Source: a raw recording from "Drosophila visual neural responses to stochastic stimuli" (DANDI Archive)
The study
The authors image neurons of the motion-detection circuit in the optic lobe of living fruit flies viewing visual stimuli. They alter ion channel expression in single cell types to ask how the timing of excitatory and inhibitory inputs affects the speed tuning of motion detection. Mi4 neurons are inhibitory medulla inputs to the direction-selective T4 cells.

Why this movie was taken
It is one of many recordings of Mi4 activity, from control flies and flies with altered channel expression; it was not chosen for what it shows. This female fly has RNAi against the calcium channel cacophony in Mi4. Mi4 neurons express GCaMP6f (brighter when calcium rises). One two-photon fluorescence panel, grey scale, fixed contrast. The clip runs 0-59.69 s (195 frames, each the average of 4 raw frames, about 0.31 s apart at the stated 13 Hz; the file's series header says 3 Hz, taken to be an error). It is an excerpt of a longer session; averaging and smoothing hide fast changes. Visual stimuli were used, but what was shown during this clip is not stored. Stripes or uniform flicker are probably stray stimulus light. Frames appear already motion-corrected, so black margins and jumps may occur. Bleaching is uncorrected; scale and orientation are unknown.

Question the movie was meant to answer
Does calcium change in Mi4 neurons of this fly during the session, and if so where, when and how quickly?

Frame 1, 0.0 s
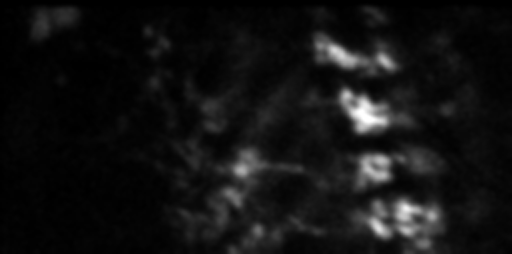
Mi4 neurons are columnar cells of the fly medulla, roughly one per point in visual space. Each sends a thin neurite through the neuropil and branches in distal and proximal layers. From other work, Mi4 is GABAergic, depolarises with fairly slow, sustained kinetics to light increments, and inhibits T4 dendrites in layer M10. For motion in T4's preferred direction, this inhibition comes from the side of the receptive field reached last, so its timing helps set speed tuning. Graded depolarisation opens voltage-gated calcium channels, and calcium drives transmitter release. Here RNAi targets cacophony, the Cav2-type channel subunit central to release at fly synapses, so calcium entry may be reduced or reshaped, though residual protein or other channels could still carry some.

At this moment GCaMP6f reveals a row of bright, evenly spaced, lobed arbors, probably one per column, facing a dimmer, more scattered set of branches in another layer. Thin neurite segments run between the two. Which layer is M10 is uncertain without orientation. The arbors differ in brightness, one being strongest, but a single frame cannot separate higher calcium from more indicator, denser membrane or better focus. This is therefore a baseline for comparison, not evidence of a response.

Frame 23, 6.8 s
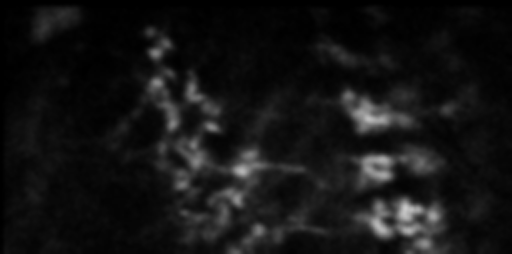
The Mi4 tissue probably tilts or shifts in depth, after several seconds in which the bright arbors only waver together. Up to about 5 s the strongest, ring-shaped and lowest arbors dip and recover within 0.3-0.6 s, notably near 2.2, 3.4 and 4.3 s. The strongest varies by up to about 17%, the others less, with no lasting decline. Shared visual drive could do this through calcium channels left after cacophony knockdown, but small changes in focus or collected light would also be shared.

The end arbor then fades steadily from about 5 s to a sixth of its level. The strongest holds until 6.2 s and loses some 40% by 6.8 s, most of it in the last step, while the ring-shaped and lowest arbors lose far less. In that same step, beaded branches opposite, barely visible before, brighten several-fold. This spares too many cells for bleaching or a global light change. Opposite calcium responses in two sets of cells are possible, but new thin processes appear, and a ring-like profile among the branches gives way to a different shape rather than merely changing in brightness. That favours a new focal plane, even though the dimmed arbors keep their outlines.

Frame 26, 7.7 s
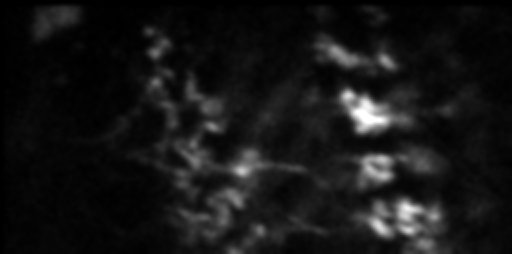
The Mi4 tissue probably swings back toward its earlier position, so the recovery of the two dimmed arbors need not mean calcium influx. They hardly change until 7.1 s, brighten steeply by 7.4 s and more modestly by 7.7 s. The strongest is then back at its earlier level with its core at the display limit, hiding its true peak, while the end arbor has regained only about half of its own. The ring-shaped arbor and the lowest ones dip slightly at 7.1 s and recover.

The beaded branches opposite peak at 7.1 s and lose about 40% by 7.7 s, so they fade as the arbors rise, and the faint oblique fibres and the neurite entering the strongest arbor regain clarity with the arbors. A common movement explains all of these together. Local light or release from surround inhibition could also depolarise the upper cells and open Cav2 or other channels left after cacophony knockdown, and a rise over 0.3-0.6 s is feasible for GCaMP6f. Those cells would then have to respond oppositely to the cells opposite and in step with unrelated fibres, so this return does not show that fast calcium entry survives.

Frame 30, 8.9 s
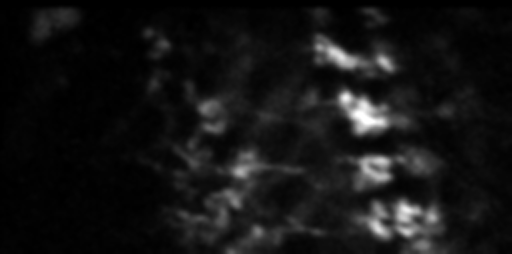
The strongest Mi4 arbor dips and recovers together with the ring-shaped and lowest arbors, repeating the shared wavering seen before the first shift. Its core falls below the display limit by 8.3-8.6 s and partly refills by 8.9 s, a loss of roughly a tenth, and the rounded cluster opposite dips too. Common visual drive could lower and raise calcium across columns like this, through channels left after cacophony knockdown, and the change suits GCaMP6f kinetics. A small shared change in focus or collected light is equally possible. Brightness alone does not show that these terminals stay depolarised.

The end arbor instead gains signal overall, with the clearest step by 8.9 s, and the outermost beaded branches opposite fade steadily while the rounded cluster and lower branches lose less. A thin neurite leading to the strongest arbor stays visible. These slower, unequal changes look like the tail of the tissue's return after the 6.8 s shift, with the structures most affected by the shift still settling.

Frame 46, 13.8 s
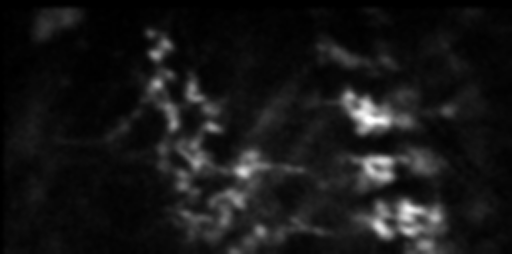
The Mi4 tissue probably tilts or shifts in depth a second time, repeating the opposing change seen at 6.8 s. The end arbor declines from about 13.2 s to a third of its level by 13.8 s and the strongest loses a little. The opposite layer, faint for several seconds, shows strings of beaded varicosities and a thin neurite leading away from them. A falling calcium level could dim the end arbor within 0.9 s, but calcium alone poorly explains the other layer, where the ring-like profile gives way to differently shaped beads and new processes appear. The beads have the same arrangement as in the first shift, as expected if the same depth is reached again, perhaps through muscle or body movement. The ring-shaped and lowest arbors and the rounded cluster brighten slightly in that final step.

Until 12.9 s the bright arbors stay high but waver together, dipping near 9.8, 10.8 and 12.0 s by about a tenth in the strongest. This could be calcium following shared visual drive, through channels left after cacophony knockdown, or small focus or gain changes.

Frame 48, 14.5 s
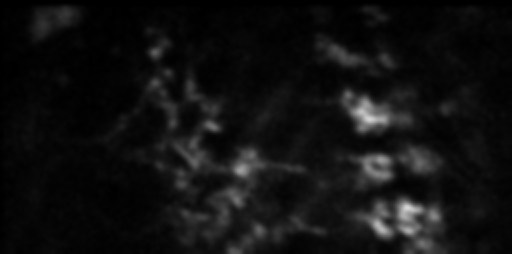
Mi4 fluorescence falls in both layers together, unlike the opposing changes described earlier. By 14.2 s the strongest arbor drops below the display limit, the lower arbors dim, and most beaded branches opposite fade, all with their outlines kept. A shared fall in calcium, for example after light dimmed across many columns, would fit: ON cells would hyperpolarise, remaining calcium channels would close, and a drop within about 0.3 s is feasible for GCaMP6f. However, the faint oblique fibres dim too, so a brief loss of focus or collected light is equally possible.

By 14.5 s the layers part again. The outer beaded branches and their thin neurite fade further, while the strongest arbor holds or brightens slightly, the end arbor recovers a little and the ring-shaped arbor stays low. This probably begins the reversal of the shift proposed at 13.8 s, although column-specific calcium could contribute. The effect of cacophony knockdown remains unresolved.

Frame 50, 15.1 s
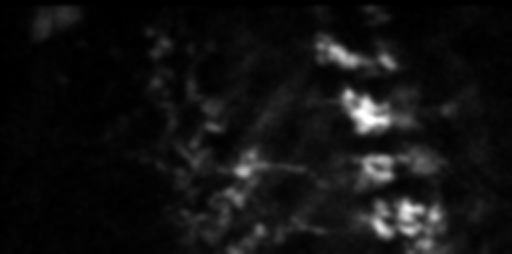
The Mi4 tissue appears to be returning to its earlier position, completing the reversal that began at 14.5 s, so the arbor recovery need not mean a new calcium influx. The end arbor brightens by 14.8 s and strongly by 15.1 s, about 2.5-fold in all, regaining distinct small lobes, and the strongest arbor gains more than half and again reaches the display limit. The ring-shaped arbor gains about a third and the lowest ones less. In the opposite layer, the outer beaded branches and their thin neurite fade mainly by 14.8 s, before the steepest arbor rise. The rounded cluster dims slightly, then recovers.

The faint oblique fibres also become clearer, and the ring-shaped arbor looks more complete, both favouring refocusing. As at 7.7 s, the same structures recover after a brief excursion, which could reflect repeated body or brain movement. A repeated local stimulus could still add calcium in the upper columns, through channels remaining after cacophony knockdown, but two episodes without stimulus timing cannot separate these.

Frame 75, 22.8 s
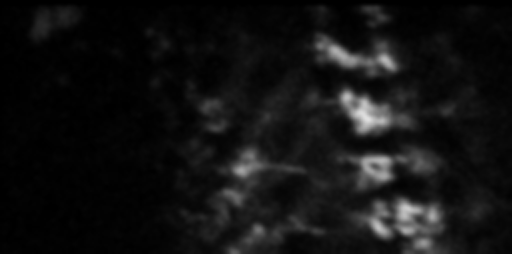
The Mi4 arbors waver in brightness together, several times over, while keeping their shapes, and the large opposing excursion between layers does not recur. The strongest arbor dips near 16.6, 17.8, 19.4, 20.9 and 22.8 s and recovers between dips, by roughly 10-20%. The ring-shaped and lowest arbors follow closely by smaller amounts, and branches opposite partly follow. Because columns move together, this is not a column-specific response. Full-field visual drive could raise and lower calcium across columns this way, through channels left after cacophony knockdown, and dips lasting 0.3-1 s are feasible for GCaMP6f. Faint fibres and haze vary too, though less than the arbor cores, so small changes in focus or collected light could do the same.

Tissue probably keeps settling beneath this: the end arbor's detached lobe brightens by 16.3-17.5 s while the outer beaded branches opposite fade, mostly by 17.5 s, and the ring-like profile opposite becomes briefly clearer near 16 s. Sustained brightness does not by itself show sustained calcium entry, because resting indicator level is unknown.

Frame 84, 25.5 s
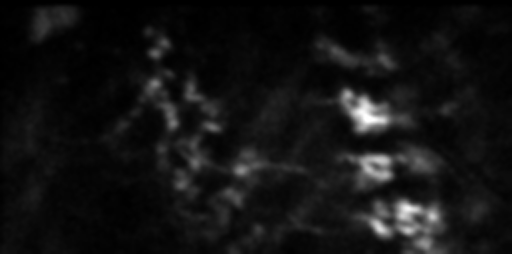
The Mi4 tissue probably shifts or tilts in depth for a third time, again bringing branches of the opposite layer into focus as the end arbor leaves it. The end arbor fades gradually from about 24 s, then sharply by 25.5 s with its outline kept. Opposite it, strings of beaded varicosities and a thin oblique neurite, only hinted at by 25.2 s, become distinct within 0.3 s. Faint haze appears beyond them, as expected if new tissue enters the focal plane. The unequal gaps since 6.8 and 13.8 s suggest movement by the fly rather than a regular stimulus.

The strongest arbor behaves differently this time. After fluctuating until 24.6 s, it brightens by 25.2 s along with the ring-shaped and lowest arbors, and its core stays bright at 25.5 s. Shared depolarisation could raise calcium in these three columns through channels left after cacophony knockdown, but a slightly different tilt or better focus could do the same.

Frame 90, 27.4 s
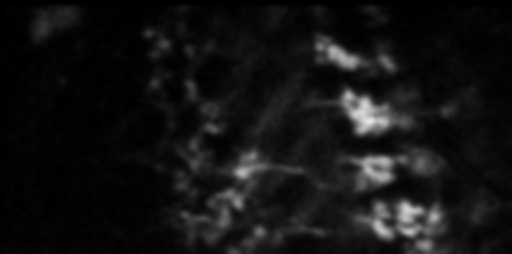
The Mi4 tissue probably completes its third shift and then returns, this time gradually. The end arbor fades to its faintest by 26.2 s and the strongest arbor dims with it, so the latter was delayed rather than spared, as I implied at 25.5 s. Both then brighten over about 1.2 s, and the end arbor regains distinct small lobes by 27.4 s. In the opposite layer, outer beaded branches peak near 25.8 s and fade mainly between 26.2 and 26.8 s, while the rounded cluster and lower branches persist. The thin neurite entering the strongest arbor vanishes and returns in step, and oblique fibres change appearance, which favours a tilt greatest near the upper columns.

The ring-shaped and lowest arbors dim by 25.8-26.2 s but recover little. That could be calcium falling after the brief shared rise near 25.2 s, through channels left after cacophony knockdown, or residual focus change. The slower recovery resembles a graded calcium rise, but its coupling to the other layer again points to movement.

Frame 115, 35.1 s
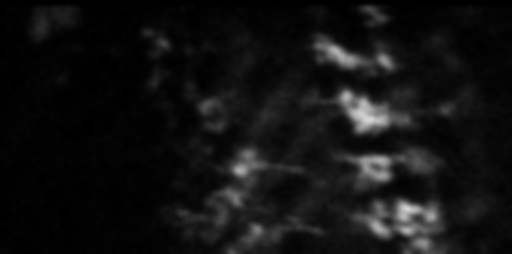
The bright Mi4 arbors brighten together once more and then become unusually steady, while the tissue settles after the third shift. The strongest arbor regains its saturated core and peaks near 28.3 s, then drops by nearly a fifth within about 0.6 s, with smaller drops in the ring-shaped and lowest arbors. From 28.9 s it only drifts down slightly, and the repeated shared dips of the first 24 s almost disappear. If those dips were calcium, visual drive to these cells probably changed or paused here, and steady calcium would pass through whichever channels remain after cacophony knockdown. A quieter fly, with less movement, would look the same.

Settling shows in the upper columns. By 28.6 s the end arbor's detached lobe brightens and another arbor, just beyond the end one, comes into view, while the outer beaded branches opposite fade, mostly by 29.8 s. The main part of the end arbor dims slowly as the arbor beyond it keeps brightening until about 32 s. Such unequal change points to slow drift in depth rather than bleaching or one shared calcium level.

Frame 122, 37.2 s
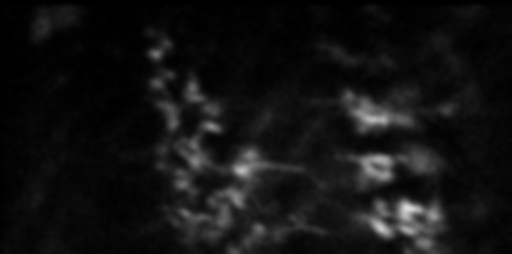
The Mi4 tissue probably shifts or tilts in depth for a fourth time, with the loss spreading from column to column. The arbor beyond the end one fades first, nearly gone by 36.6 s. The end arbor declines steadily from about 35.7 s, while the strongest brightens slightly, holds until 36.3 s, slips at 36.6 s and drops mainly by 37.2 s. At 36.6 s the ring-shaped arbor, the strongest's side branch and the rounded cluster opposite also dip, and all recover by 36.9 s, so that step is probably a brief shared loss of focus or light rather than calcium. The lowest arbors change little.

A dark edge crossing the columns could also lower calcium in sequence. However, beaded varicosities opposite, only hinted at by 36.9 s, become distinct within 0.3 s, replacing a ring-like profile there. The strongest arbor's side branch also persists as its main lobes dim. Both favour a new focal plane over calcium falling through channels left after cacophony knockdown.

This onset follows the third by about 11.7 s, as the third followed the second, so my 25.5 s argument from irregular timing is weaker; stimulus-locked movement or calcium remains possible.

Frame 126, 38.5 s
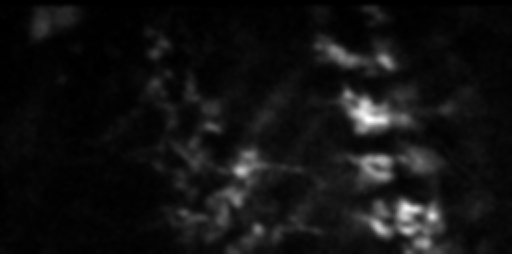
The Mi4 tissue probably returns from its fourth shift, the upper columns coming back together rather than in sequence. The strongest arbor loses another quarter by 37.5 s and the end arbor stays faint. Both brighten by 37.8 s and keep climbing, the strongest just reaching the display limit by 38.5 s, and the arbor beyond them reappears faintly. The ring-shaped arbor also dips by about a fifth, recovering a little later, and the lowest gain modestly from a small dip.

Depolarisation shared by the upper columns could add calcium through channels left after cacophony knockdown, and a rise over about a second suits GCaMP6f. However, the strongest arbor doubles from its minimum while its side branch gains only about a third. In the opposite layer, the outer beads peak at 37.5 s and fade as the arbors rise, and the thin oblique process near them is clearest at about 37.8 s and then fades, as if crossing the focal plane. The rounded cluster dims by nearly a third until 37.8 s and partly recovers. Together these favour refocusing, greatest near the upper columns, with any calcium component still inseparable.

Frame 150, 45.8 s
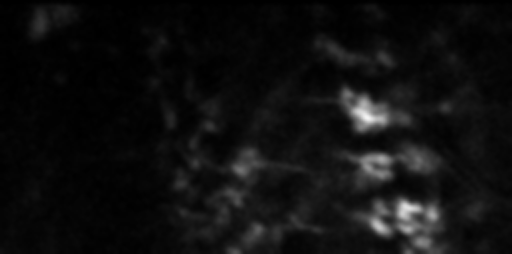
The Mi4 tissue probably settles after the fourth shift, then begins a fifth. Until about 42 s the end arbor's detached lobe and the arbor beyond it brighten while outer beads opposite fade, the slow return seen after earlier shifts. Shared wavering of the bright row resumes: the strongest arbor peaks near 40.3, 41.2, 42.2 and 44.0 s and dips between, with the ring-shaped and lowest arbors following. Fluctuating calcium, through channels left after cacophony knockdown, is possible, but so is changing focus or collected light.

Between 44.3 and 45.8 s the end arbor fades sharply and the one beyond nearly vanishes. The strongest arbor's core instead brightens until 45.5 s, and then it, the ring-shaped arbor and the rounded cluster opposite are dimmer at 45.8 s. The cluster loses its bright centre, an elongated bead appears among the outer branches, and the neurite entering the strongest arbor sharpens by 45.5 s. Such mixed gains and losses again favour a tilt, starting at the end columns. This onset comes only about 8 s after the last, so the regular 11.7 s spacing noted at 37.2 s does not hold, weakening the case for stimulus locking.

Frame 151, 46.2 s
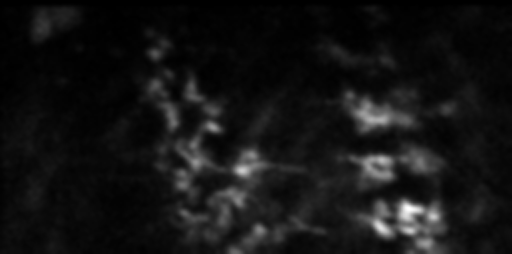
The Mi4 tissue probably completes the steep part of its fifth shift, as the two layers change in opposite directions within about 0.3 s. The strongest arbor loses a quarter of its signal and its bright core while its side branch brightens, and the end arbor fades further. The ring-shaped and lowest arbors and the diffuse lobe beside them brighten together by about 10-15%, recovering from the dimmer level at 45.8 s. In the opposite layer, strings of beaded varicosities become distinct, including near the end columns where little was visible, and the rounded cluster and lower branches brighten strongly too.

Several of these beads were already faintly present at the same positions, so a rapid calcium rise through channels left after cacophony knockdown could contribute, and GCaMP6f can rise this fast. Against calcium alone, the thin neurite entering the strongest arbor weakens by about half, while faint haze beyond the beads becomes clearer. This fifth recurrence of the same sequence, with the end columns fading before the opposite beads appear, again favours tilt or depth movement.

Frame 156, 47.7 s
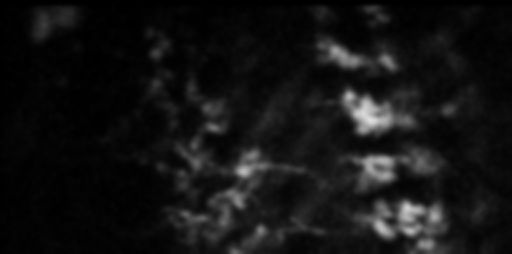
The Mi4 tissue probably passes the extreme of its fifth shift at about 46.5 s and then returns gradually. At 46.5 s the outer beads of the opposite layer are brightest, a thin neurite leads away from them, and the end and strongest arbors are at their dimmest. Both arbors then brighten together over about 1.2 s, the strongest roughly doubling, the end arbor regaining its detached lobe and the arbor beyond it reappearing. Meanwhile the outer beads and their neurite fade, while the rounded cluster holds.

The strongest arbor's main lobes gain signal but its side branch does not, which favours refocusing over a calcium rise shared by the whole terminal. The ring-shaped arbor dips at 46.8 s and recovers, while the lowest arbors lose their brief gain of 46.2 s and stay near their level just before it. Calcium there could have risen briefly and fallen as channels left after cacophony knockdown closed, but one frame of altered focus or collected light would look the same.

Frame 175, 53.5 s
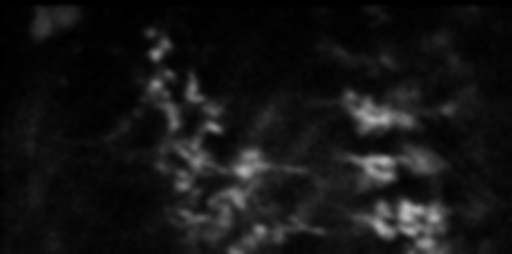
The Mi4 tissue probably finishes settling from its fifth shift, then enters a sixth. At 48.6 s the strongest arbor reaches the display limit and the end and lowest arbors also brighten, while the outer beads opposite fade. By 49.5-49.8 s the strongest and lowest arbors have dimmed again. A short shared depolarisation could drive calcium through channels left after cacophony knockdown, though focus or collected light could also change their level together. From 50.5 to 52.6 s the strongest arbor is nearly steady. The end arbor's main part fades while its detached lobe persists and the arbor beyond it brightens to its highest level so far by 52 s, an unequal drift like that after the third shift.

By 53.5 s the end arbor and the one beyond almost vanish. The strongest loses signal from its main lobes but not its side branch, and the ring-shaped and lowest arbors largely hold. Opposite, beaded varicosities and an oblique neurite become distinct, with faint haze beyond. This sixth repeat of the same coupled pattern favours movement over calcium, and its onset, 7-8 s after the fifth, again argues against one fixed period.

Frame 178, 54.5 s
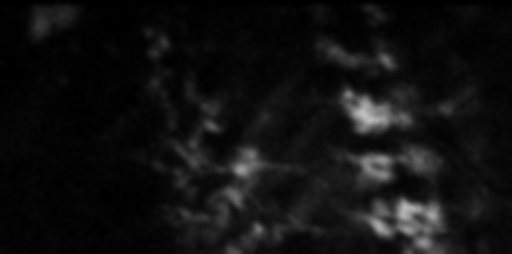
The Mi4 tissue probably returns from its sixth shift within about a second, beginning with a brief loss of signal in both layers. At 53.8 s the strongest arbor and the diffuse lobe beside the ring-shaped one lose about a quarter, the ring-shaped and lowest arbors and the rounded cluster some 10-20%, and the outer beads nearly a third, while the already faint end arbor hardly changes. A shared calcium fall after light dimming is possible, but so is lower collected light; a similar joint loss came just before the second return, at 14.2 s.

The layers then part. The strongest arbor's main lobes and the end arbor brighten through 54.2 and 54.5 s, while the outer beads and their oblique neurite fade further and the rounded cluster recovers. The strongest arbor's side branch stays weaker than at 53.5 s, and the ring-shaped arbor does not recover with its neighbour. This uneven gain again favours refocusing near the end columns over calcium entering the whole terminal through channels left after cacophony knockdown, although a smaller calcium rise could be superimposed.

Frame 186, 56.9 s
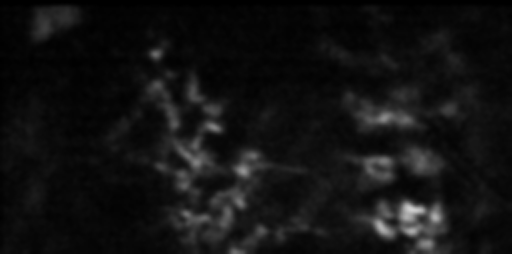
The Mi4 tissue probably completes its sixth return and then shifts a seventh time, after only about 3 s. Until about 55 s the end arbor brightens, the neurite entering the strongest arbor and the oblique fibres become clearer, and the outer beads opposite fade. By 56.0 s those beads reappear while the upper arbors have dimmed only slightly. The steep loss follows: by 56.6 s the end arbor almost vanishes and the strongest loses half its signal from its main lobes but not its side branch. By 56.9 s the strongest is fainter still, the neurite and oblique fibres have faded, and a thin process leads away from the beads.

This shift reaches further than earlier ones. The ring-shaped arbor and the rounded cluster opposite, largely spared before, lose about 40% between 56.0 and 56.9 s. Here the beads lead the steep arbor loss, so the fixed order I described at 46.2 s does not hold. Coupled changes in unrelated fibres still favour movement. The lowest arbors dim a little overall while their brightest core gains slightly; calcium entering through channels left after cacophony knockdown could contribute to that, but so could sharper focus.

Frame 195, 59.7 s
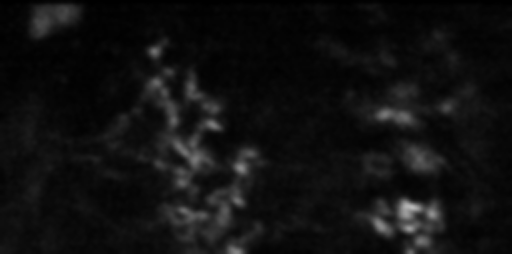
The Mi4 tissue probably stays displaced and drifts further, instead of returning within a second or two as after earlier shifts. The ring-shaped arbor, already fading at 56.9 s, loses most of what remained by about 59 s and does not recover. The adjacent diffuse lobe falls only slightly, and the lowest arbors stay visible but lose a fifth to a third of their signal. The strongest arbor soon loses its outer lobe and keeps only a dim core, and the end arbor stays almost absent.

Falling calcium could dim the ring-shaped arbor with its outline kept, but the neurite entering it fades in step, as does the thin neurite from the rounded cluster opposite, which itself dims. Meanwhile the outer beads brighten a little and thin processes leading away from them become clearer, as does patchy signal beyond that layer. Losses and gains together favour a slowly deepening tilt now reaching further columns. The excerpt ends displaced, leaving no clear Mi4 calcium response and no measure of what cacophony knockdown does to calcium entry.

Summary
Mi4 cells are columnar, GABAergic neurons of the medulla that contact the bases of T4 dendrites (PMC5435463). From other work, they depolarise slowly and persistently to light increments, and calcium entry at their terminals drives release. Cacophony knockdown should reduce that entry. GCaMP6f here shows a row of compact arbors, probably one per column, facing beaded branches in another layer.

The dominant event is a repeated, coupled change. The upper arbors fade while beads and thin neurites appear opposite, near 6.8, 13.8, 25.5, 37.2, 46, 53.5 and 56.3 s. The same structures appear each time. The first six reverse steeply within about 1-2 s, followed by slower settling. The last persists and deepens until 59.7 s, when the ring-shaped arbor has lost four fifths of its signal and the lowest arbors a quarter to two fifths. New processes appear and side branches survive as neighbouring lobes fade, so the tissue probably tilts or shifts in depth.

Between shifts, the arbors waver together by roughly 10-20% in the strongest, with dips irregularly about 1-2 s apart. This is clear before 24 s, nearly absent from 29 to 35 s, and returns later. Beneath both, a slow drift dims the end arbor's main part while the arbor beyond it brightens, which bleaching alone would not do.

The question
This movie answers only in part: GCaMP6f fluorescence changes, but calcium change is not established. The largest changes are in the upper columns and the opposite layer, over about 0.3-1.5 s, and different structures come into focus, which favours movement. The best calcium candidate is the shared wavering of the strongest, ring-shaped and lowest arbors, changing over 0.3-0.6 s. Faint fibres and haze follow at about half its size or less, so focus or collected light could explain it too. A control fly examined for comparison also shows its labelled arbors displaced repeatedly, so movement is not peculiar to the knockdown. Without stimulus timing or a reference marker, neither response speed nor the effect of cacophony knockdown can be judged.

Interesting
1. The tissue shifts recur irregularly, about 3-12 s apart, and mostly reverse. Muscle contraction or body movement could displace the brain. I am fairly confident of movement, but not of its cause or independence from the stimulus. Filming the fly, logging stimuli and imaging volumes with a calcium-insensitive red marker would test it.

2. The shared wavering of the bright row stops for about 6 s and then resumes. It could be calcium following full-field visual drive that paused, through channels left after the knockdown, or small movements that ceased. Confidence in calcium is low. Red-normalised imaging during timed light steps, in control and knockdown flies, would separate these.

3. The strongest arbor's side branch repeatedly keeps its signal while the main lobes lose theirs. It could be a separate calcium compartment or another cell's process, but more likely lies at another depth. Confidence in compartment-specific calcium is low. Single-cell labelling with volumetric imaging would show its identity and dynamics.

